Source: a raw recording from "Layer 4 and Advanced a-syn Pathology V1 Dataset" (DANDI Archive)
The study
Alpha-synuclein preformed fibrils, which seed Lewy-like aggregates, were injected into mouse primary visual cortex (V1), and neuronal calcium was imaged there in living mice, in layer 4 at 3-6 months and at an advanced stage at 11-13 months.

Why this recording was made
It is one of many in the advanced-stage set, not chosen for its content. Live Thy1-jRGECO1a mouse 1223, 12 months after injection; the file does not say whether it received fibrils or was a control. Two-photon imaging of jRGECO1a, a red calcium indicator in excitatory neurons that brightens when they fire; it does not label aggregates. The run is labelled DG, read as drifting gratings; stimulus times are not stored. Left: fluorescence, fixed contrast. Right: same field, dF/F above each pixel's 30th percentile, black 0% to white +35%; fine speckle is noise, embossed edges are tissue motion. Raw frames 377-976 of 1500 at 10 per second, averaged in fours: 150 frames, 0 to 59.6 s. Frames are rigidly aligned and smoothed in space and time, so brief events are blurred. Bleaching is uncorrected; scale and orientation are unknown.

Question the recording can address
Which parts of the field, if any, change in brightness during the run, when, and how are changes distributed?

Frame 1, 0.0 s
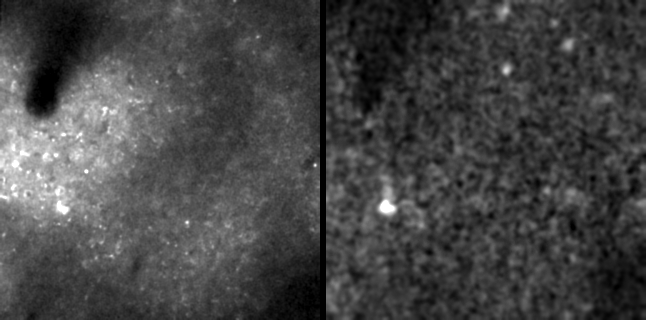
This is the visual cortex of a living mouse, where excitatory neurons carry jRGECO1a, a protein that brightens when it binds calcium. When such a neuron fires, voltage-gated channels admit calcium within milliseconds; pumps and buffers then clear it. In V1 of Thy1-jRGECO1a mice the signal halves within about 0.1 to 0.2 s after a grating response (PMC6181368), so with the averaging used here even a brief burst looks like a glow of about a second. Drifting gratings normally recruit V1 neurons selectively by orientation and direction, so scattered, intermittent responses would be expected. In other work, seeded alpha-synuclein raised spontaneous activity and synchrony in mouse somatosensory cortex (PMC8643497), but this animal's treatment is unknown and aggregates are not visible here.

Labelled tissue is brightest around a dark, elongated gap, probably a blood vessel, which excludes the indicator and shadows tissue below it. Some bright puncta there may be indicator held in lysosomes, as reported for jRGECO1a (PMC4846379), or lipofuscin in an ageing brain, rather than active neurons.

At this moment activity is sparse. One compact source at the edge of the bright patch is at or above +35%, probably a neuron with raised calcium, and a fainter extension from it could be a dendrite or a neighbour. Three small spots far from it are weakly elevated, while most of the field stays within noise. One frame cannot show whether these signals are rising or decaying, or tied to a grating.

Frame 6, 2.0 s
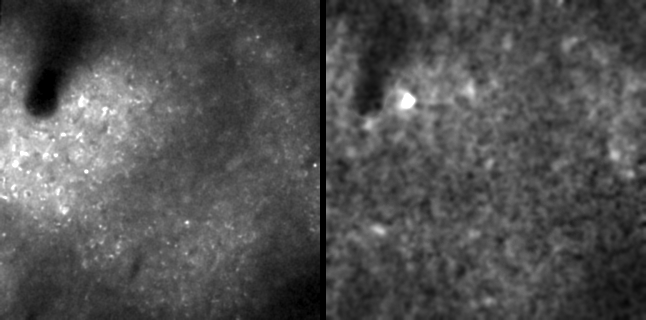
Activity passes between different neurons rather than persisting in one set, as expected if each cell fires a brief burst and then clears its calcium. The source at the edge of the bright patch, which spans two adjoining bright structures, stays at or above +35% until 0.4 s, dims by 0.8 s and is gone by 1.2 s. Its raw fluorescence falls too, which supports a calcium transient over a static deposit. Its faint extension fades first, as a thin dendrite might, though a neighbour remains possible.

A second cell farther out in the patch rises and fades between 0.4 and 1.2 s. Just below the patch, another compact source stands out at 1.2 s, nearly reaches +35% at 1.6 s and is fading at 2.0 s, with matching raw fluorescence. Beside the vessel, one spot appears at 0.8 s; an adjoining one joins it by 1.6 s and dominates at 2.0 s, so these are probably two neighbours or two parts of one cell.

From 1.6 s, a weak, diffuse rise spreads around this site and across the far side of the field. It may be shared input activating neuropil (dendrites and axons), but slight focus drift could contribute. A grating response cannot be confirmed.

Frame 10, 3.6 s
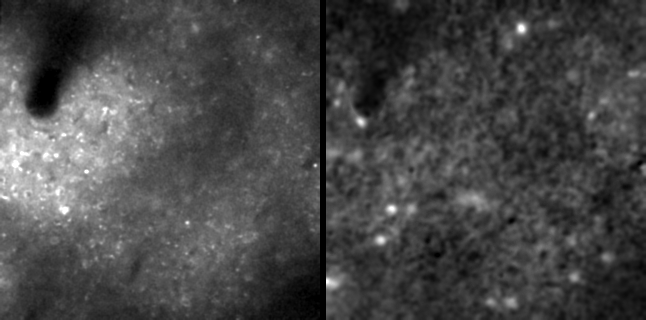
Activity shifts from one or two cells at a time to a scattered group firing nearly together. The source beside the vessel stays strong at 2.4 s, when a separate neuron at the patch's upper outer edge, already rising at 2.0 s, peaks; both are dimming at 2.8 s and sink toward the brightened background by 3.6 s. A pair at the lower edge of the patch also starts: its upper member is at or above +35% at 2.4 s and the lower one follows by 2.8 s. A source at the vessel's tip and several distant ones peak with them and hold through 3.2 s. Most dim together by 3.6 s, as expected when firing stops and calcium is cleared; the most distant upper cell fades more slowly, and one at the field's margin, rising from 2.8 s, is still strongly lit.

Two of the responders appear as small rings at 2.8 s, which fits cell bodies with indicator excluded from the nucleus. One upper-edge member of the pair was already bright at rest, so not every bright structure here is an inert deposit.

Such scattered co-activation suggests shared input, perhaps a grating or a spontaneous network event. Diffuse fluorescence peaks at 2.8 s and falls by 3.6 s. During the rise, fine static structure keeps its contrast, so shared neuropil input fits better than a focus change.

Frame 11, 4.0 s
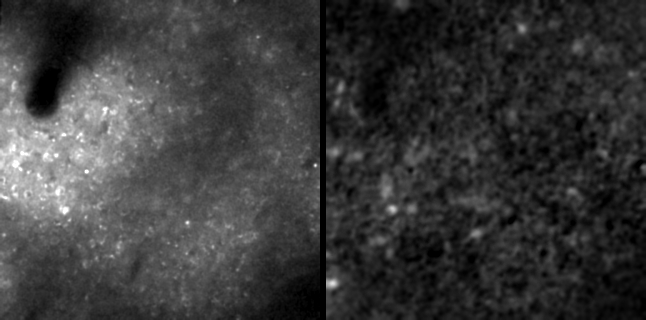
The network is returning toward quiet after the co-activation, and its members clear their calcium at different rates. The source at the vessel's tip and the lower member of the pair, both still strong at 3.6 s, have nearly vanished, and the most distant upper cell has now dimmed sharply. The upper member of the pair, the one already bright at rest, decays more slowly. It may still be firing, or it may hold more indicator, which buffers calcium and can prolong the transient; these frames cannot separate the two. The cell at the margin also stays elevated, fitting its later start.

The diffuse signal falls further, including a broad patch of neuropil beyond the pair, as expected if shared input is ending, although focus drift is still possible.

Two weak rises appear: an elongated one beside the upper pair member, perhaps a dendrite or neighbour, and a compact one farther out. Both are well below the earlier peaks and need later frames to confirm.

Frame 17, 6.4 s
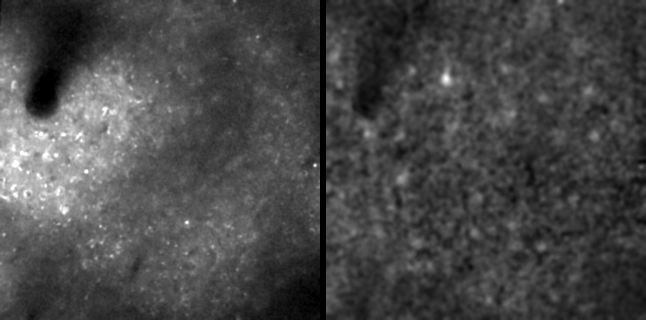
The network falls quiet and then builds a second, weaker round of activity, with different cells taking part in turn. By 4.4 s the diffuse signal is near its lowest and the cell at the margin is clearing its calcium, while the upper pair member stays bright until 4.8 s, then fades by 5.6 s. That plateau followed by a fairly quick fall favours continued firing over slow calcium buffering alone.

The compact weak site noted at 4.0 s proves to be active: it flares at 5.6 and 6.0 s and has lost more than half of its rise by 6.4 s. Two distant sources rise at about the same time. At 6.4 s a new source at the patch's upper edge brightens abruptly, probably a neuron just starting to fire.

From 5.2 s the tissue brightens broadly while the vessel stays dark, consistent with shared neuropil input, though focus drift is not excluded. The weak rise at the vessel's tip, starting at 4.8 s, could be neural or a small shift of the vessel wall. Without stimulus times, neither round can be assigned to a grating.

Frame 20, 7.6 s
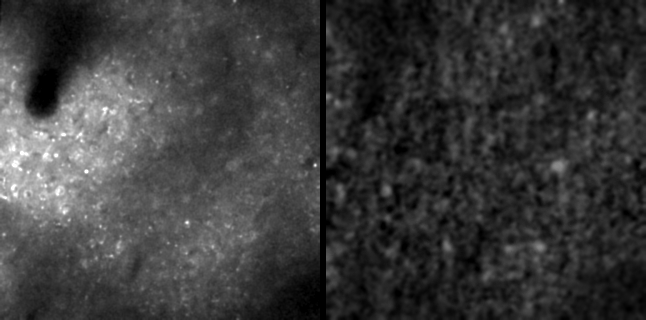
The second round of activity ends, and the network returns to a quiet state with only a few weakly active cells. The neuron at the patch's upper edge stays bright through 6.8 s, then dims by 7.2 s and is lost in noise by 7.6 s, so its calcium is cleared within about a second. A faint, thin streak beside it at 6.8 and 7.2 s could be a dendrite.

Two adjoining sources lower in the patch take turns: one peaks at 6.8 s and is gone by 7.6 s, while its neighbour first stands out at 6.8 s, peaks near 7.2 s and is still fading. This offset favours two cells firing in sequence, and the later one lies over a ring-shaped cell body.

The diffuse signal falls from 6.8 s as most of these sources fade, consistent with waning neuropil input, though focus drift remains possible. The vessel-tip spot also peaks and fades, so its origin stays unresolved. A distant source emerges at 7.6 s and needs confirmation.

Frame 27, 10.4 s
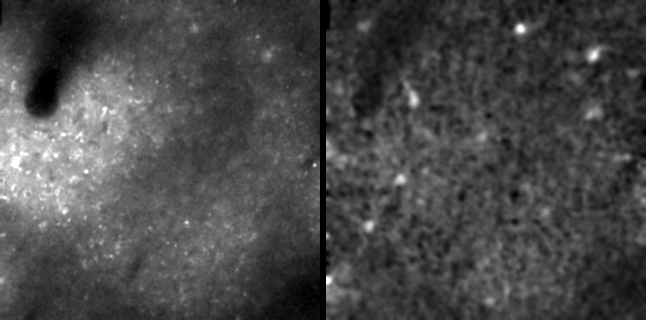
The network reaches its quietest point so far, then builds a third, broader round of activity. The distant source noted at 7.6 s persists at 8.0 s and is fading at 8.4 s, supporting a real transient. Two sources below the patch and the far-side neuropil rise weakly with it, and all have largely subsided by 8.8 s.

Recruitment restarts inside the patch: by 9.6 s three small sources are weakly active. Two fade, while the third strengthens through 10.4 s. The earliest strong responder is the cell at the field's margin seen in the first round; it rises at 9.6 s and is near +35% by 10.0 s. Two distant upper cells, a source at the patch's lower edge and one beside the vessel join from 10.0 s. The last has a thin extension, probably a dendrite.

This staggered build-up suggests spreading or shared excitation. The tissue shifts slightly at 10.4 s, so some new spots could be displaced structure, but fine static structure keeps its contrast as the field brightens, which argues against a focus change as the main cause of the broad rise. Movement can also accompany arousal, which raises V1 activity in other mouse work, but that link is a guess here.

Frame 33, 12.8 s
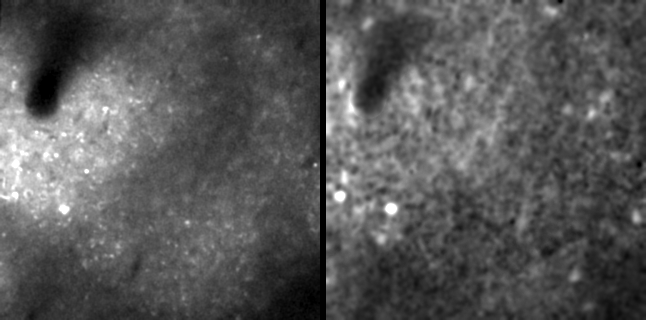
The third round dies away, then a new burst begins in a different pair of cells. The patch cell fades after 11.2 s, and the upper distant cell clears its calcium gradually through 12.0 s. A source on the far lower side flares at 10.8 s, is joined by a dimmer neighbour at 11.2 s, and both fade by 11.6 s, so recruitment is still staggered.

The vessel-side source goes quiet at 11.2 s, returns at 12.0 and 12.4 s, then sinks into the background. Its repeated shape supports a neuron firing again over a one-off focus artefact. Two adjoining distant sources peak with it, perhaps through shared input.

At 12.8 s two cells at the patch's lower edge jump to or above +35%; one is probably the upper pair member seen earlier. Both also brighten in raw fluorescence, favouring strong firing. The diffuse signal, lowest around 12.0 s, rises simultaneously. One vessel edge brightens, so slight motion accompanies it, but fine static structure keeps its contrast overall, so much of the broad rise is probably true diffuse fluorescence, such as neuropil calcium.

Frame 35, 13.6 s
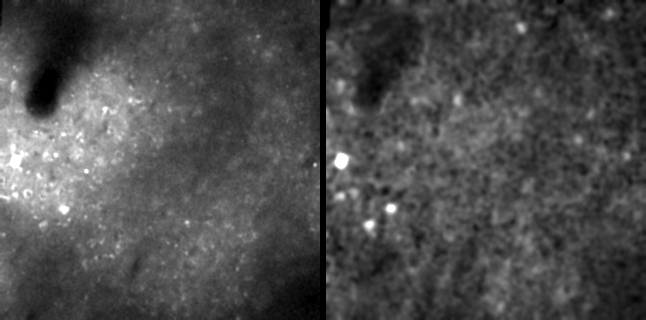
The burst passes from its first two cells to new ones, so individual neurons fire in overlapping sequence rather than as one fixed group. A neuron deeper in the patch reaches or exceeds +35% at 13.2 s and is strongly lit across its whole body by 13.6 s, in raw fluorescence too. This fits a firing cell body with calcium still high. As it rises, the nearby lower-edge cell, still at or above +35% at 13.2 s, falls sharply, so it has probably stopped firing and is clearing calcium; a ring-shaped neighbour beside it brightens to about +28% at 13.2 s and then fades. The upper pair member stays bright, as in its earlier plateau, which suggests continued firing. A roughly triangular cell body just below the patch edge, separate from the pair's lower member and already active in the third round, is at or above +35% by 13.6 s, along with a few weaker distant ones.

The diffuse signal drops as these cells brighten, and the bright vessel edge fades with it. Slight motion probably accompanied the broad rise, though waning neuropil input could explain most of the fall.

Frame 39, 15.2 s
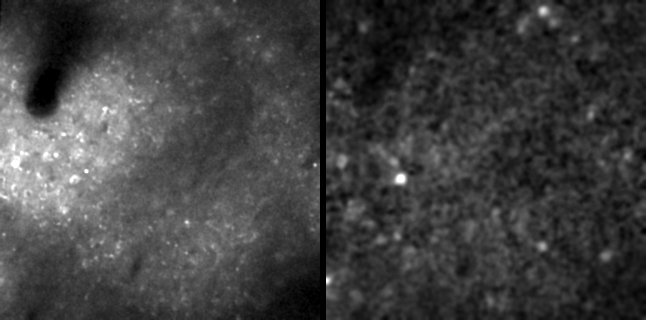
The burst ends cell by cell while a new, smaller set of neurons takes over. The upper pair member drops from bright to a weak residue by 14.0 s and to background by 14.4 s. That is compatible with normal clearance, since the signal in these mice can halve within about 0.2 s (PMC6181368). The triangular cell just below the patch stays at or above +35% at 14.0 and 14.4 s and is almost gone by 15.2 s. The neuron deeper in the patch stays at or above +35% through 14.4 s, shrinks slightly at 14.8 s, then collapses by 15.2 s in raw fluorescence too, which fits sustained firing followed by calcium clearance.

The patch neuron that strengthened in the third round, barely detectable at 14.4 s, lights up again at 14.8 s and stays bright. A thin, beaded streak running from it toward the vessel side is probably a dendrite, though a neighbouring process is possible. Far away, one upper cell starts to fade as its neighbour rises, so the hand-over is not confined to the patch.

The diffuse signal sinks gradually while the vessel stays dark, consistent with waning neuropil input; faint vessel-edge outlines show that some motion remains.

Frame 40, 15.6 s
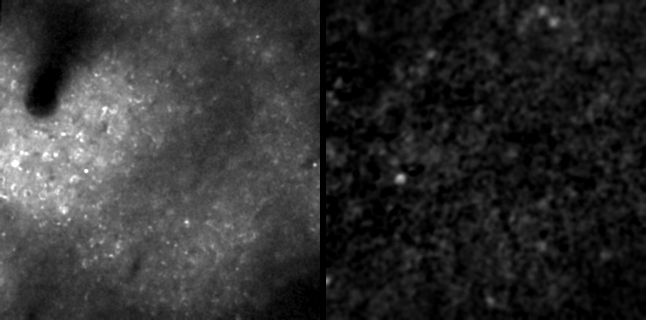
The network drops back toward quiet, and the small set of neurons that took over at 14.8 s is already clearing its calcium. The patch neuron falls from at or above +35% to a clearly lower but still raised level, so its firing has probably slowed or stopped. The beaded streak beside it fades almost to background first, as expected if a thin dendrite clears calcium faster than the cell body, though its weaker signal would also reach noise sooner.

A bright punctum next to this neuron stays bright in raw fluorescence but shows no matching rise. This fits stored indicator or lipofuscin better than an active cell.

The two distant lower sources nearly vanish. Of the upper distant pair, one dims sharply while its neighbour persists weakly, completing their hand-over.

The diffuse signal falls across the field in a single step, by about 4%, while the vessel stays dark. Fine static structure keeps its contrast through the drop, which argues against a focus change and fits neuropil calcium falling as shared input ends.

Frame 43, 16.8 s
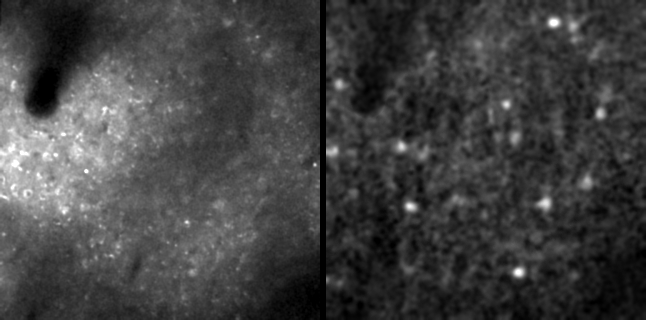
The network falls to its quietest state yet, then recruits its most widely scattered group since the first co-activation. At 16.0 s the patch neuron is almost back in the noise, so its calcium is largely cleared, and the diffuse signal is at its lowest so far.

At 16.4 s the tissue brightens broadly, with only a few cells leading: a distant lower source, a new upper distant cell with a weaker one beside it, and one beside the vessel. By 16.8 s about ten sources are active, inside and outside the patch, and several distant ones appear as soft, soma-sized glows in raw fluorescence. This favours real firing in those cells. The weaker upper cell, the one that took over at 15.2 to 15.6 s, now reaches +35% and overtakes the new one, so three upper cells in the same area keep different timing.

A diffuse rise before most cell bodies light up fits shared input reaching neuropil first, then driving selected neurons to spike; a grating or spontaneous event could supply it. Neuropil in V1 does respond coherently to moving gratings in other mice (PMC5519560). Fine static structure keeps its contrast as the field brightens, so a focus change is an unlikely cause, although a thin paired streak at the vessel suggests slight movement.

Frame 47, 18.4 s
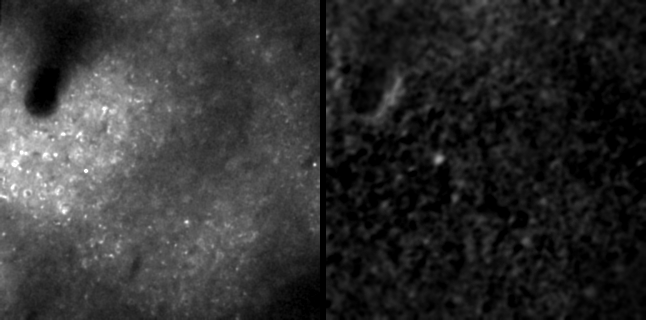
The scattered group falls silent within about a second, and the network sinks back to low activity. Most members are still lit at 17.2 s, but by 17.6 s many have dropped into the noise together. Two outlast them: a distant lower cell, at or above +35% through 17.6 s, and a mid-field cell that rises late, peaks at 17.2 s and is still fading at 17.6 s. Both are nearly gone by 18.0 s. The lower cell's soma-sized glow in raw fluorescence fades too, as expected if it fired longer and then cleared its calcium.

The shared drop fits the end of a common input, with diffuse neuropil signal falling until 18.4 s. However, one vessel edge brightens from 17.6 s, so tissue movement probably sharpened the loss; the two persistent cells argue against motion alone.

At the patch's outer edge, a compact source appears weakly at 18.0 s and strengthens by 18.4 s, probably a neuron starting to fire as the others stay quiet.

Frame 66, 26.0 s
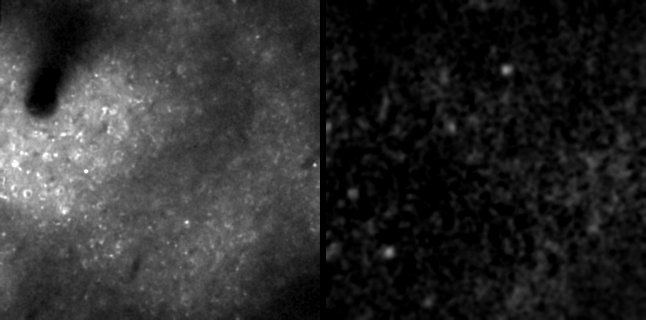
Neurons keep firing in small, changing sets, and the strongest response comes from one cell acting largely alone. The source at the patch's outer edge is gone by 19.6 s. At 19.6 and 20.0 s the background sinks below baseline over about three quarters of the field, yet a patch cell and a far-side cell stay lit, the latter with a soft soma-sized glow in raw fluorescence. At 21.2 s a wider group responds: a distant upper source is near +35%, with several patch and lower sources. The upper source stays raised from 20.8 to 22.8 s with two peaks, probably two bouts, and is dark by 23.6 s.

By 24.4 s a ring-shaped patch neuron, undetectable at 23.6 s, is at or above +35% and holds there to 25.2 s. It is the ring that brightened briefly at 13.2 s, and its raw fluorescence shows cytoplasmic indicator around a nucleus. Only a weak residue remains at 26.0 s, as two other cells, one distant and one below the patch, become active.

The diffuse signal rises at 20.8 and 22.4 s, but is lower when this neuron peaks. Broad brightening and strong firing are therefore separable: the former may be neuropil input or focus drift, while the latter probably reflects cell-specific drive, though no grating can be assigned.

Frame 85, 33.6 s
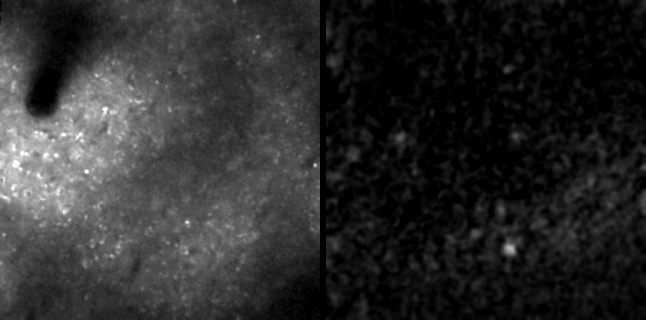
The network still answers in small, changing sets, and firing moves from the far lower field to the patch and back. The cell below the patch, active at 26.0 s, is lost in the noise at 27.2 s and near or above +35% at 28.4 s, which favours a second bout of firing. It lights with several lower-field cells, the strongest inside a broad patch of raised neuropil. Two of these show soma-sized glows in raw fluorescence, so local shared input probably drove real spiking.

By 29.6 s that group is dark and the diffuse signal has collapsed, yet a neuron just beyond the vessel's tip fires strongly: it rises at 28.8 s, reaches +35% at 29.2 s, falls to about half at 30.0 s and peaks again at 30.8 s, two bouts 1.6 s apart. Another patch source peaks in the gap, at 30.0 s, and a mid-field cell joins the second bout. At 31.6 s almost all are faint and even the noise speckle is nearly erased, with fine structure dimming in step, so a small focus or light change may hide weak activity. Strong firing without a diffuse rise again points to cell-specific drive.

At 33.6 s far-side neuropil brightens weakly and one lower cell leads. Patch rings look less distinct than at 26.0 s, so a focus change may shape the slow diffuse swings.

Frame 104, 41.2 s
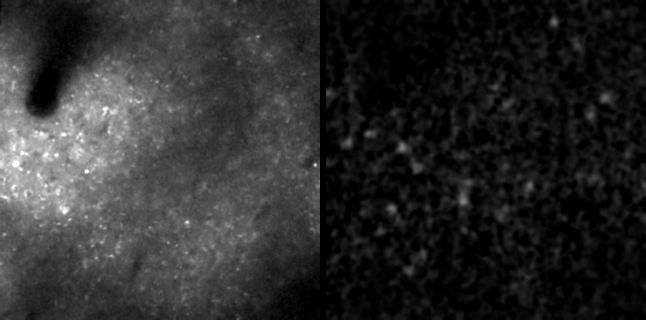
The network keeps handing strong firing to different neurons, while some cells are called back repeatedly. The upper pair member nears +35% at 34.8 and 35.2 s, and the ring-shaped lower member lights with it, so the pair from 2.8 s fires together again. The upper one is weakly raised at 37.6 and 41.2 s, possibly in separate bouts.

At 35.6 and 36.0 s nearly the whole field falls below baseline, erasing even the noise speckle. Diffuse fluorescence drops about 6%, in rough proportion to local tissue brightness, while fine static structure keeps its contrast. Defocus or lower light would dim that structure too, so a brief fall in neuropil calcium fits better, though other causes are not excluded and weak activity could be hidden.

At 36.8 s the ring-shaped patch neuron of 24.8 s fires strongly again, 12 s later. At 38.8 s neuropil around the vessel brightens as the far lower side dims, roughly reversing 33.6 s; regional input or tilt could do this. From 39.6 to 40.4 s the neuron just beyond the vessel's tip is at or above +35%, and the cell below the patch is strongly lit at 40.0 s, about 12 s after its 28.4 s bout. Both are weak or lost by 41.2 s. Such return times hint at a repeating drive, perhaps the gratings, but stimulus times are missing.

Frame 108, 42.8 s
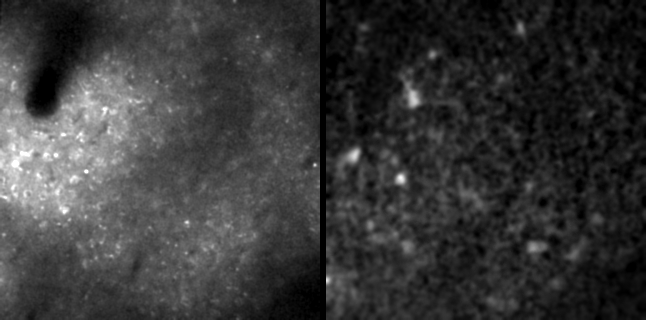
Firing moves from a distant group back to the patch, and both hand-overs take about a second. The weak distant source of 41.2 s proves to be a neuron starting a burst: it reaches or exceeds +35% by 41.6 s, stays there at 42.0 s, shrinks at 42.4 s and is lost by 42.8 s. Its soma-sized glow in raw fluorescence appears and fades in step. A faint streak beside it, visible while it peaks, may be a dendrite. Two sources farther out, one at the margin, share its onset, which suggests common input. A lower source also starts weakly at 41.6 s but lasts longer and is still lit at 42.8 s.

As this group clears its calcium, a patch cell brightens at 42.4 s and strengthens. By 42.8 s a second patch source and the vessel-side site join it. The upper pair member peaks briefly at 42.4 s, another short bout.

The diffuse signal rises with the patch cells but was low during the distant burst. That fits regional neuropil input, though focus drift could also contribute.

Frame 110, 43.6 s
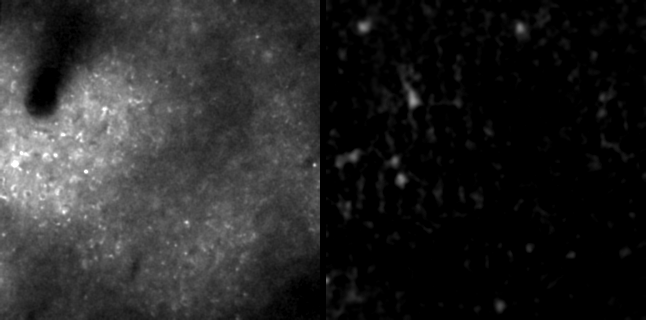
The network's firing wanes, but a few neurons stay active as the diffuse signal collapses. The main patch cell holds its calcium through 43.2 s, then dims by 43.6 s, while the smaller source beside it stays weakly lit. The source at the patch's edge near the margin fades, leaving a two-lobed residue that could be two cells or a cell and a process. The lower source of 42.8 s is largely gone by 43.2 s, when another near the lower margin appears and starts to fade.

The vessel-side neuron declines more slowly, with thin extensions still visible that are probably dendrites. A distant upper cell also persists, and a spot flanking the vessel brightens against the falling background; that suggests firing, though vessel-wall movement could contribute there.

As at 36.0 s, the speckle disappears over much of the field. Parallel streaks in the patch indicate tissue motion, so a focus or light loss probably exaggerates these declines beyond any drop in neuropil input.

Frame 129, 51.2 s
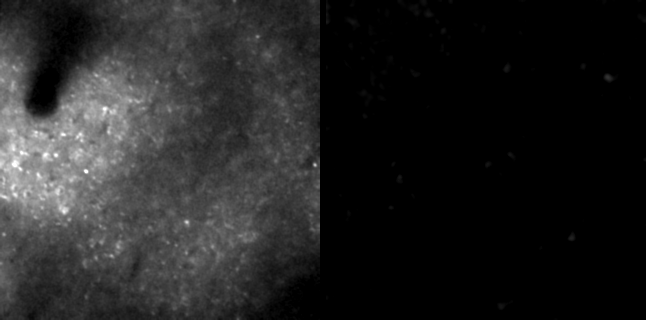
The network makes three more rounds of firing, each with a different leading cell, before detectable activity nearly disappears. At 44.8 s the neuron just beyond the vessel's tip, a far-side cell and one below the patch are active over raised diffuse signal. The vessel-tip neuron is weak at 46.0 and 47.2 s and moderately lit at 48.8 s. This return to the same compact site favours a second bout over chance motion. At 47.2 s a neighbour of the earlier cell below the patch leads instead, and the upper pair member is raised again.

At 48.8 s the ring-shaped patch neuron of 24.8 and 36.8 s leads for a third time, again after 12 s, with a bright ring in raw fluorescence, so cytoplasmic calcium has probably risen around its nucleus. So regular a return is what a repeating stimulus would produce, but stimulus times are missing. A cell toward the patch's outer edge joins it. Both are dark by 50.0 s, fitting calcium clearance.

At 50.0 and 51.2 s even the noise speckle is almost erased, and patch texture softens at 51.2 s. Focus or light loss, perhaps added to bleaching, probably hides weak firing, so this is not proof of silence.

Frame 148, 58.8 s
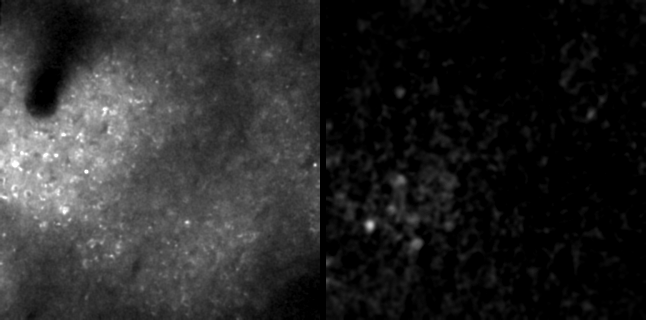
The network resumes its changing rounds of firing, so the near-blank field at 51.2 s was a reversible dip; bleaching alone cannot explain it. At 52.4 s a lower far-side cell leads over a weak diffuse rise. By 53.6 s the neuron at the patch's upper outer edge that fired at 2.4 s fires strongly again, with short extensions that are probably dendrites and local brightening in raw fluorescence; several distant cells join at 54.0 s, and it has cleared its calcium by 55.2 s. A distant upper cell then leads, with a soma-sized glow. The field goes almost blank again at 55.6 and 56.0 s, its deepest dip, so activity there is largely unreadable. At 56.4 s the cell just beyond the vessel's tip is lit, and it is gone by 57.6 s.

The triangular cell at the patch's lower edge is lit weakly at 55.2 and 56.4 s, fainter at 57.6 s and much brighter at 58.8 s, probably a second bout as nearby neuropil rises.

The diffuse signal favours the upper field at 53.6 s and the lower patch at 58.8 s, from regional input or focus tilt. Strong firing at 55.2 and 56.4 s, when it is low, again supports cell-specific drive, though no grating can be assigned.

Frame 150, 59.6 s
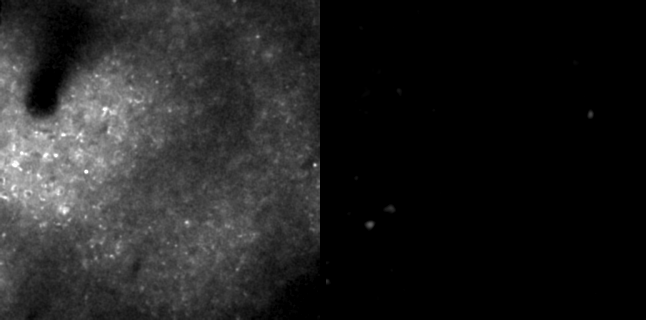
The latest round of activity ends cell by cell, leaving only a few neurons with detectable calcium. The lower-edge patch cell stays at or near its peak through 59.2 s, then dims by 59.6 s, as expected when firing slows and calcium starts to clear. Its neighbour, probably the upper pair member because it lies over a cell body bright at rest, strengthens at 59.2 s and then fades. The soma-sized cell below the patch falls first, and a third patch source is gone by 59.6 s, so decay is staggered here too.

The diffuse signal retreats from the far side by 59.2 s, then collapses everywhere at 59.6 s with nearly all the speckle, while raw fluorescence dims by about 5%. As at 36.0 s, fine static structure keeps its contrast in this last step, which fits a fall in neuropil calcium better than focus or light loss, though weak activity may be hidden. A small far-side source stays visible against that falling background, so its calcium is probably still raised, though local tissue movement remains possible.

